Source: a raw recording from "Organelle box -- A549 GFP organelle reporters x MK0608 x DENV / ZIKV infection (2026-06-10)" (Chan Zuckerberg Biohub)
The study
Live A549 human lung adenocarcinoma cells carry a GFP organelle marker and an mCherry virus reporter. Wells are uninfected or infected with dengue or Zika virus, and receive MK-0608, an inhibitor of viral genome replication, or its solvent DMSO.

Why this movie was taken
It is one of 16 fields of well D2 (dengue virus plus MK-0608, 30 µM), in a collection comparing infection and drug arms; it was not chosen for what it shows. Comparison wells with this marker are uninfected with DMSO, uninfected with MK-0608, and dengue with DMSO. Top left: GFP-TOMM20, mitochondrial outer membrane (maximum projection, perhaps not the full cell depth). Top right: label-free phase, one plane. Bottom left: mCherry reporter pAL40, a dengue infection sensor; from general knowledge, such sensors are anchored in the endoplasmic reticulum and move into the nucleus when cut by the viral protease. Bottom right: merge, GFP green, mCherry magenta. Spinning-disk confocal, 0.352 µm per pixel. Four frames, at 0, 6, 12 and 18 h after the first; filming began a few hours after virus was added, exact delay and dose not given. Cells can move, divide or detach unseen between frames. Gamma 0.7, fixed contrast, no bleaching, drift or focus correction.

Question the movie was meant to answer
In dengue-exposed cells given MK-0608, do the sensor's distribution, the mitochondria or the cells change over 18 h, and if so, how and when?

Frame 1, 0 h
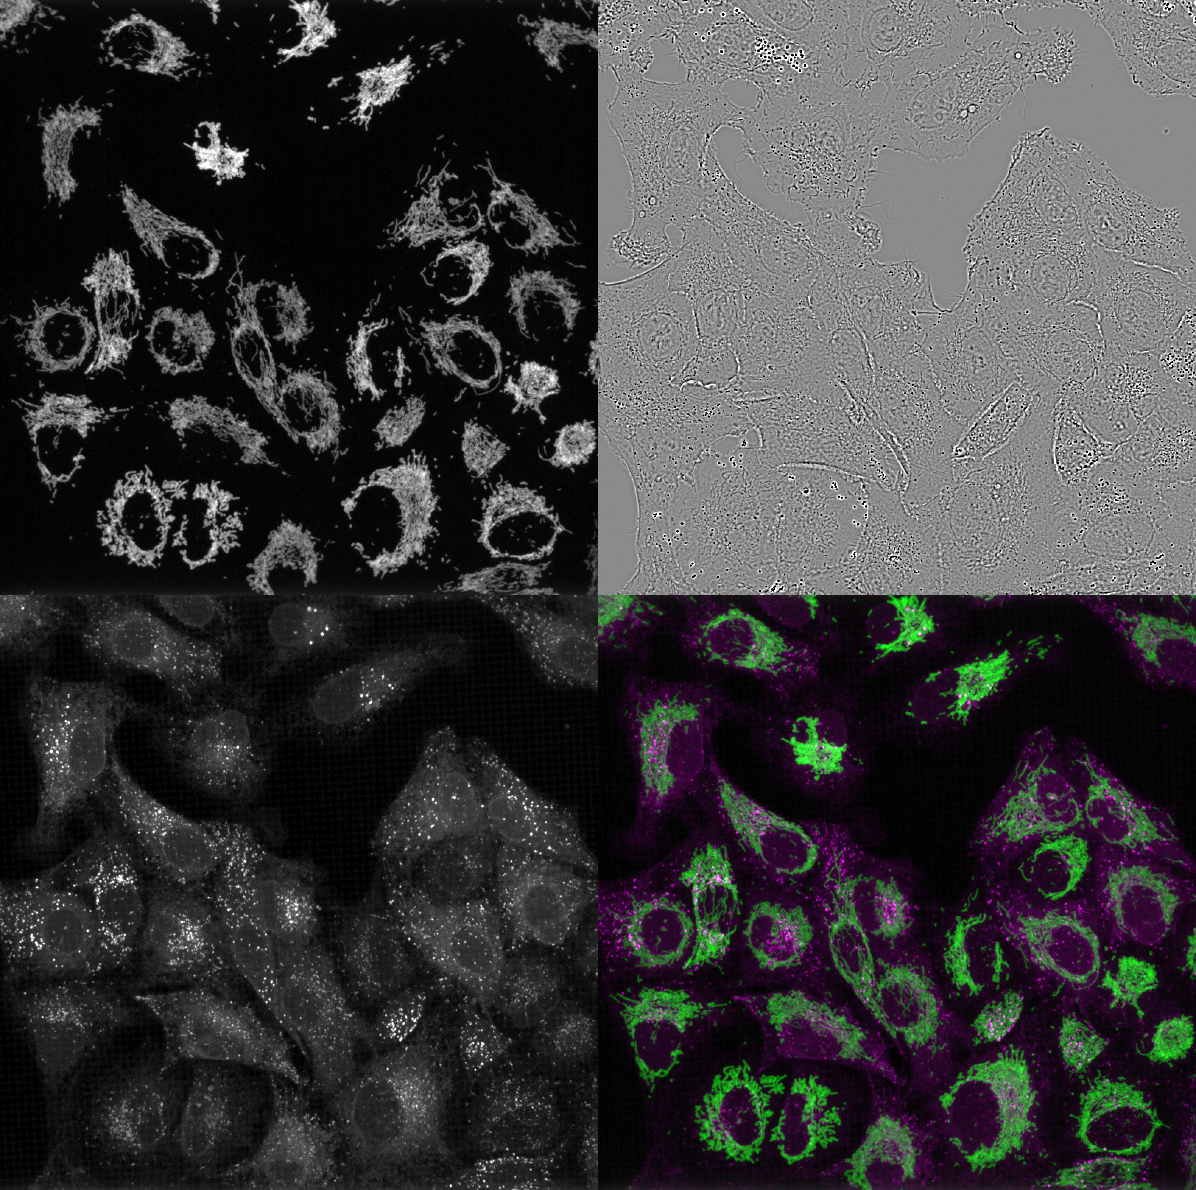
These A549 cells are a host for dengue virus under a drug that should stop it copying its genome. From other work, the incoming RNA is translated at the endoplasmic reticulum into a polyprotein, which host proteases and viral NS2B-NS3 cut apart; NS5 polymerase then amplifies the genome. MK-0608, a nucleoside analogue, blocks that amplification but not entry or first translation, so a little protease could still form. If the sensor works as expected, cleavage would move mCherry from the cytoplasm into the nucleus. Over 18 h the movie asks whether it does, and whether mitochondria, which dengue can remodel, stay normal.

At this start the cells look healthy: they are mostly spread flat in a sheet with open gaps, and TOMM20 marks branched, tubular mitochondria wrapped around or beside the nuclei. Two neighbours with matching networks are probably recent daughters. The sensor forms a weak cytoplasmic haze with many bright puncta, perhaps lysosomes holding degradation-resistant mCherry, or aggregates. Several nuclei carry a faint signal, close to or slightly above their cytoplasm, but none stands out strongly. That faint signal could be baseline leakage or out-of-focus cytoplasm, so it sets the reference rather than showing infection; neither does it prove that cells are uninfected.

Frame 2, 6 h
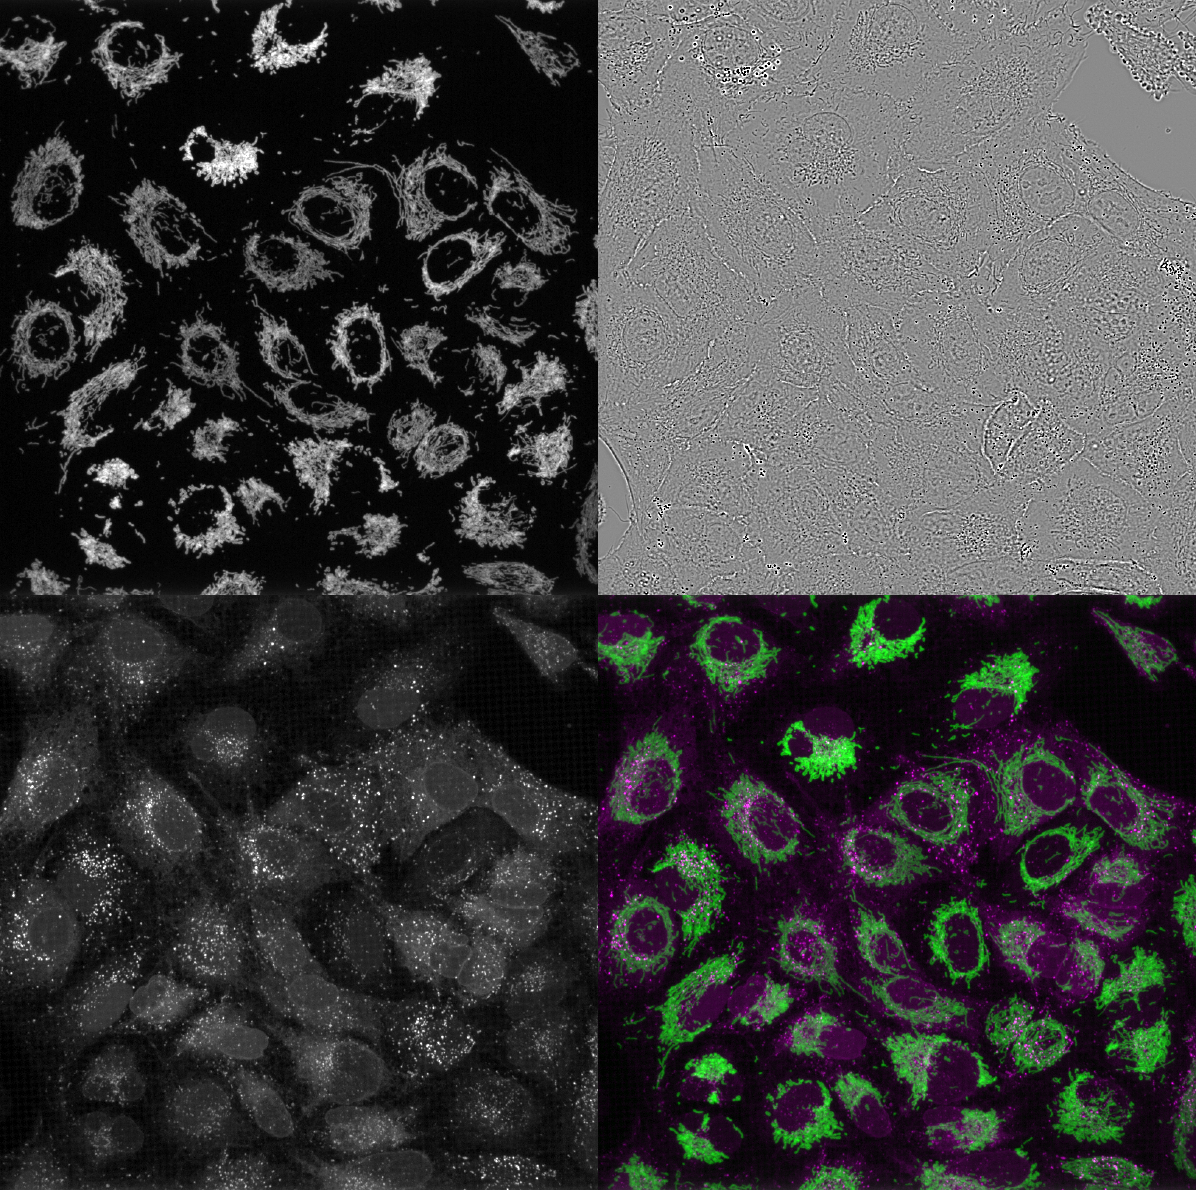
The cells are spreading and probably dividing, so the drugged, virus-exposed culture still behaves like a healthy epithelial sheet. The large cell-free gap between the upper and middle cells has filled, leaving open space mainly at one corner, and more mitochondrial networks occupy the field. Several small, closely paired cells in the lower half look like daughters, although six hours between frames hides the divisions and migration may also bring cells in.

TOMM20 still marks long, branched tubules around most nuclei. The few compact or clumpy networks resemble those at the start, so there is no general fragmentation or collapse.

The sensor is still mostly cytoplasmic and in puncta. A few nuclei stand out as smooth, faint discs, up to about twice their surroundings, but most equal their cytoplasm or are darker. Low-level cleavage by protease made from incoming RNA could cause this, but so could leaked mCherry fragments, or changes in cell shape and focus. Uninfected cells, with or without the drug, also include a few nuclei this distinct, so the shift is too weak to call infection. In dengue fields without the drug, about 30 nuclei already stand out sharply at this time. The drugged culture therefore lags, as expected if MK-0608 is holding back protease supply, though an unequal virus dose between wells could look the same.

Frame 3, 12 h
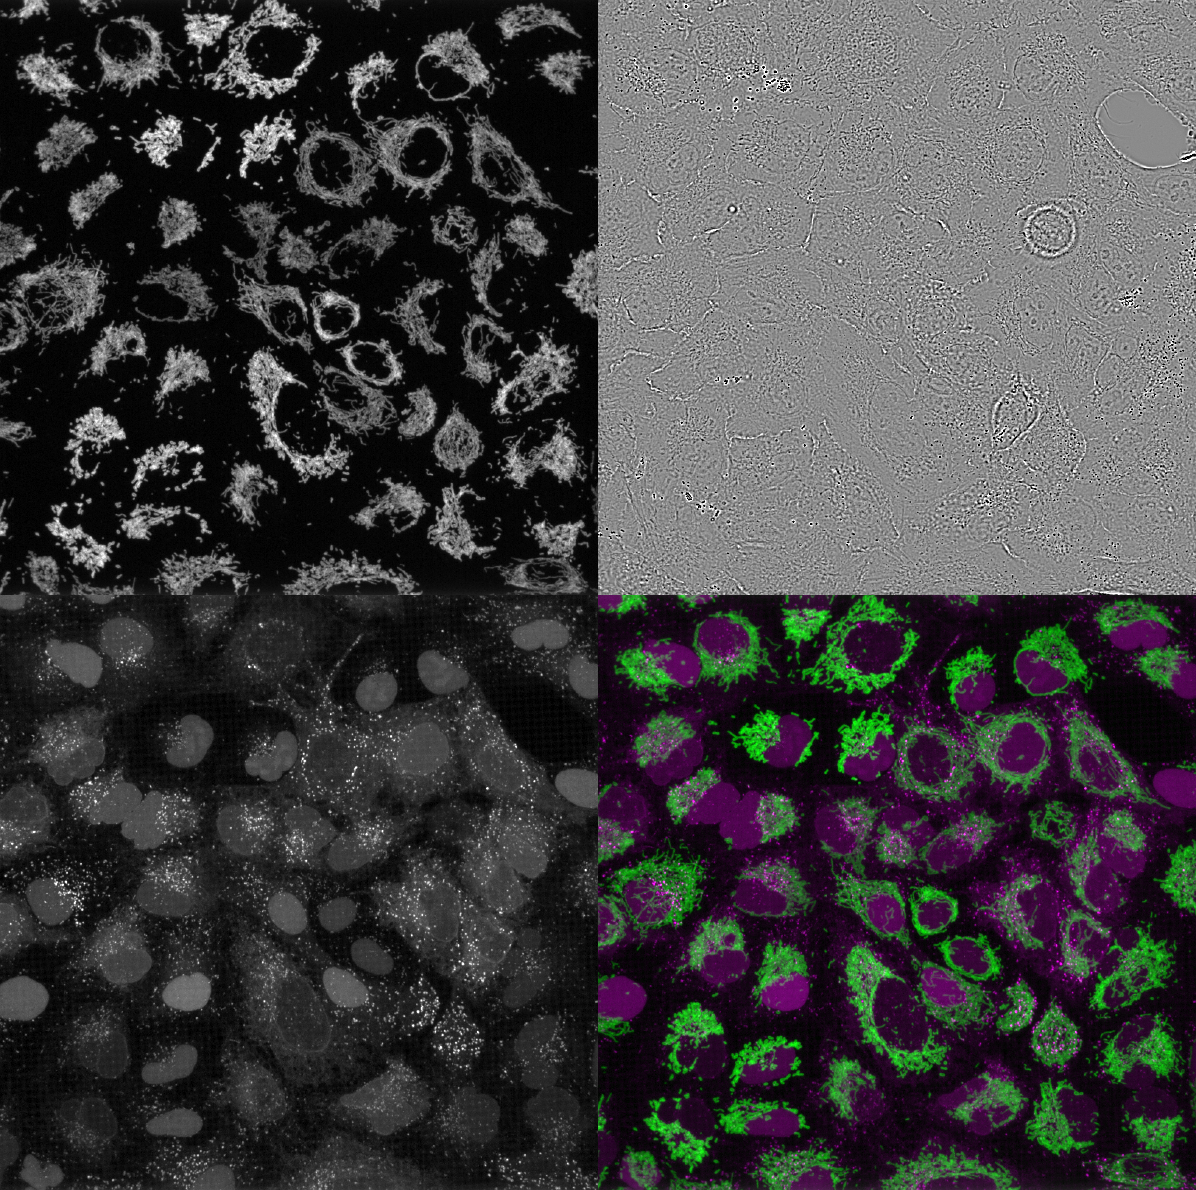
The sensor is now redistributing into the nucleus in many cells, the clearest change so far. About 25 nuclei are smooth discs at least twice as bright as their surroundings, and in a brighter subset little cytoplasmic haze remains. That favours release from the membrane and nuclear import over out-of-focus haze. Uninfected cells show no such shift at this time, with or without MK-0608, so neither the drug nor time in culture explains it and dengue protease is the likely cause. The protease could come from incoming RNA or from incomplete block of replication, which the sensor cannot separate. Dengue fields without the drug hold more such nuclei, about 40, so this culture still lags. Other cells keep the sensor in cytoplasm and puncta, so the response is uneven.

The sheet keeps closing, leaving the corner gap as a small oval hole. One rounded cell is probably in mitosis, though detachment is possible, and two small neighbouring cells with matching mitochondrial rings are probably daughters. Several filled nuclei are kidney-shaped or lobed, with mitochondria in the hollow.

TOMM20 still marks tubules in most cells. Some cells with bright nuclei have shorter, thicker mitochondria, but similar compact networks existed earlier, so no link to cleavage is established.

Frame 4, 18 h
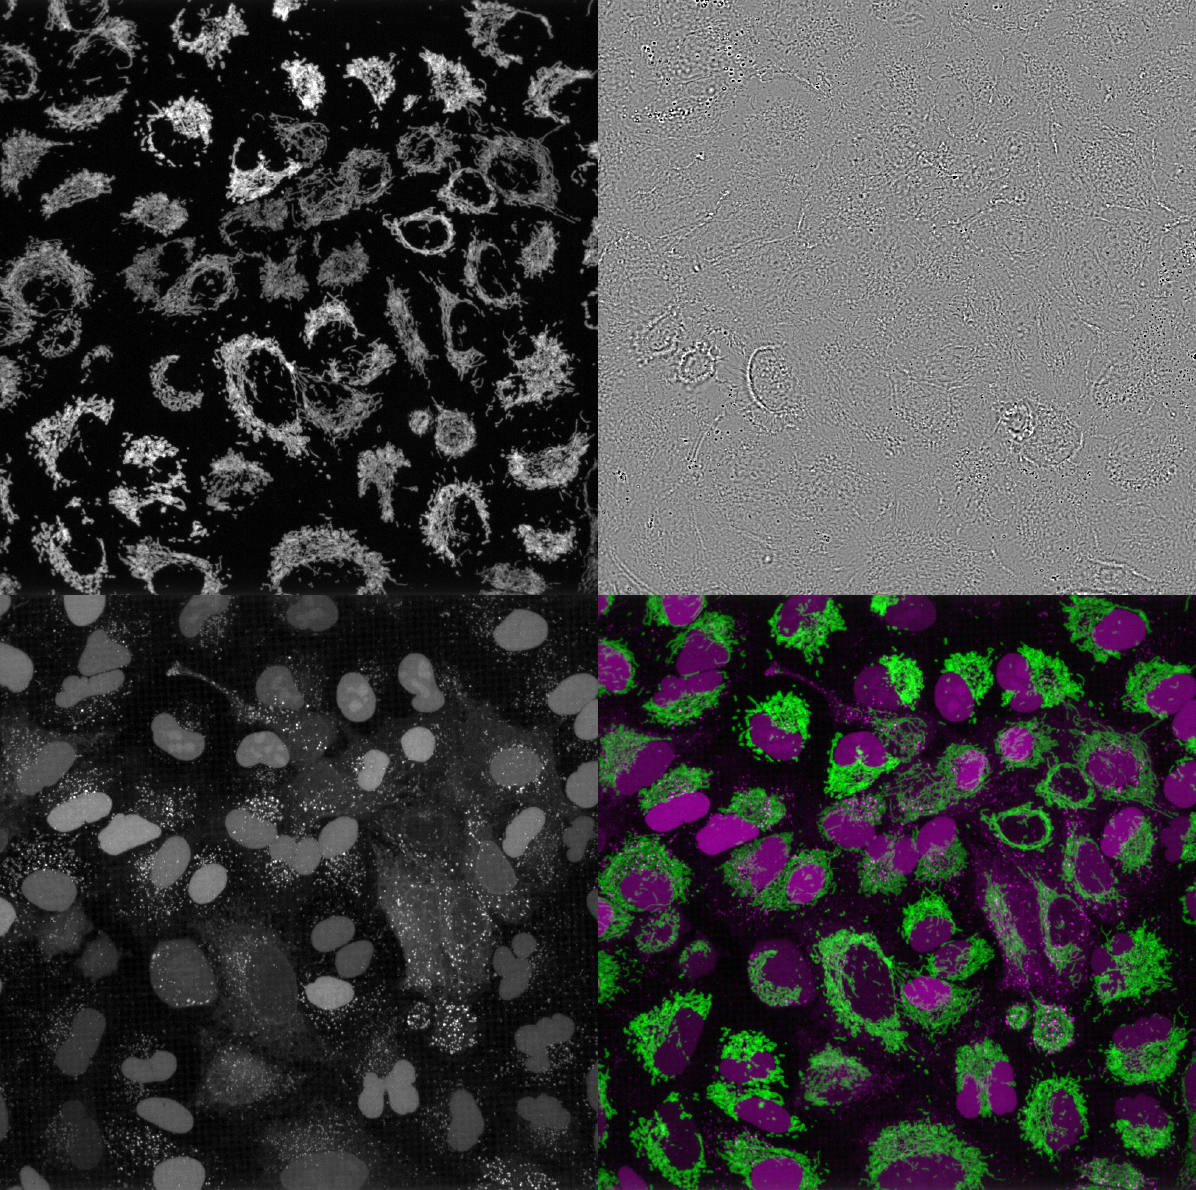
The sensor has now moved into the nucleus in most cells: about 45 nuclei are at least twice their surroundings, against about 25 at 12 h, and the brightest exceed earlier ones while their cytoplasmic haze is low. Uninfected cells still show no such shift with or without the drug, so progressive cleavage by dengue protease is the best reading, and MK-0608 has not fully stopped its production. The number of positive nuclei now matches dengue fields without the drug, which passed 40 by 12 h; the drugged cells look delayed rather than protected. A few cells still hold the sensor in cytoplasm and puncta around dim nuclei.

More nuclei are kidney-shaped or lobed, often with mitochondria packed into the indentation. Flavivirus replication compartments gather beside the nucleus (PMC10754076) and might press on it. However, lobed nuclei also occur in dengue cells without MK-0608 and in some uninfected cells given it, so neither virus nor drug is required; abnormal mitosis is another possibility.

Where one cell had rounded at 12 h, two flat cells with matching mitochondrial rings now lie side by side, so it probably divided. Both have very little mCherry, like the cell there earlier. TOMM20 still marks tubules in most cells, with short pieces in some, so the network has not collapsed generally. The oval gap has closed. A shrunken, granular cell beside a sensor-speckled neighbour is probably dying. Elsewhere, three rounded cells carry mCherry throughout the cell; they may be in or just past mitosis, or dying.

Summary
Dengue's incoming RNA can be translated into protease before any genome copying, and replication then supplies more. MK-0608 should block the copying. The sensor reports protease when its mCherry leaves the endoplasmic reticulum for the nucleus. At 0 h it was mainly cytoplasmic haze and puncta, with only faint nuclear signal, and at 6 h few nuclei stood out, no more clearly than in uninfected cells. At 12 h about 25 were at least twice their surroundings, and by 18 h about 45, most cells, with the strongest nuclei brighter than before. This gradual, uneven rise suggests cleavage and import continuing at different times in different cells. A similar dengue sensor in other cells began moving about 8 h after infection and then rose steadily (PMC9640912).

Meanwhile the cells kept spreading and dividing: large gaps at 0 h shrank to a corner at 6 h, an oval hole at 12 h and a closed sheet at 18 h, and a cell rounded at 12 h was probably two daughters by 18 h. TOMM20 showed tubular networks throughout, though some were shorter or more compact. Lobed nuclei were present by 12 h and common by 18 h.

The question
Largely answered for the sensor. Its distribution clearly changes: doubtful at 6 h, definite in about 25 cells at 12 h and in most cells at 18 h. Uninfected fields, with and without MK-0608, show no comparable shift in 18 h, so the change depends on virus exposure. Dengue protease made despite the drug is the best explanation.

Two dengue fields without the drug had about 30 bright nuclei at 6 h and over 40 at 12 h; two drugged fields had 4 to 7, then 25 to 27. By 18 h the counts were similar. MK-0608 therefore seems to delay the response by roughly one 6 h interval rather than prevent it. This rests on one well per arm, so unequal virus dose is not excluded. The sensor cannot tell protease from incoming RNA from protease after leaky replication.

The cells form a closed sheet with more indented nuclei and little visible loss. Mitochondria show no general collapse, and fragmentation across the field did not change clearly or separate infected from uninfected fields. That measure could miss changes in single cells; shorter networks in some cannot be tied to the sensor. Six-hour intervals also hide each cell's onset.

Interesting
1. Kidney-shaped and multilobed nuclei at 18 h often hold mitochondria in their indentation, and many are sensor-positive. They also appear in dengue cells without the drug and in some uninfected drugged cells, so neither is strictly required. A filled nucleus also shows its outline better, which could exaggerate the link. Viral compartments or faulty division may contribute. Stain DNA, double-stranded RNA and lamin in all four arms, and score nuclear shape.

2. A few cells beside strongly positive neighbours still hold cytoplasmic sensor at 18 h, and several have long, thin mitochondrial tubules. Such holdouts remain in dengue fields without the drug too, so MK-0608 is not needed for them. They may be uninfected, infected later or resistant; the mitochondrial link is tentative. Two other cells with ring-like networks, probably daughters of the cell rounded at 12 h, have almost no mCherry, so low expression could hide infection. Stain NS3 after imaging and measure tubule length against the nuclear-to-cytoplasmic ratio.

3. Two compact cells full of puncta stay at nearly the same place from 0 to 18 h. They were separate at first and touched from 6 h; neither filled its nucleus with sensor, and by 18 h one had shrunk to a small ball. If they are the same cells, they are stressed or slow to die from before the sensor response, so virus need not be the cause. mCherry may be stored in lysosomes; faster imaging with lysosome and caspase dyes would tell.

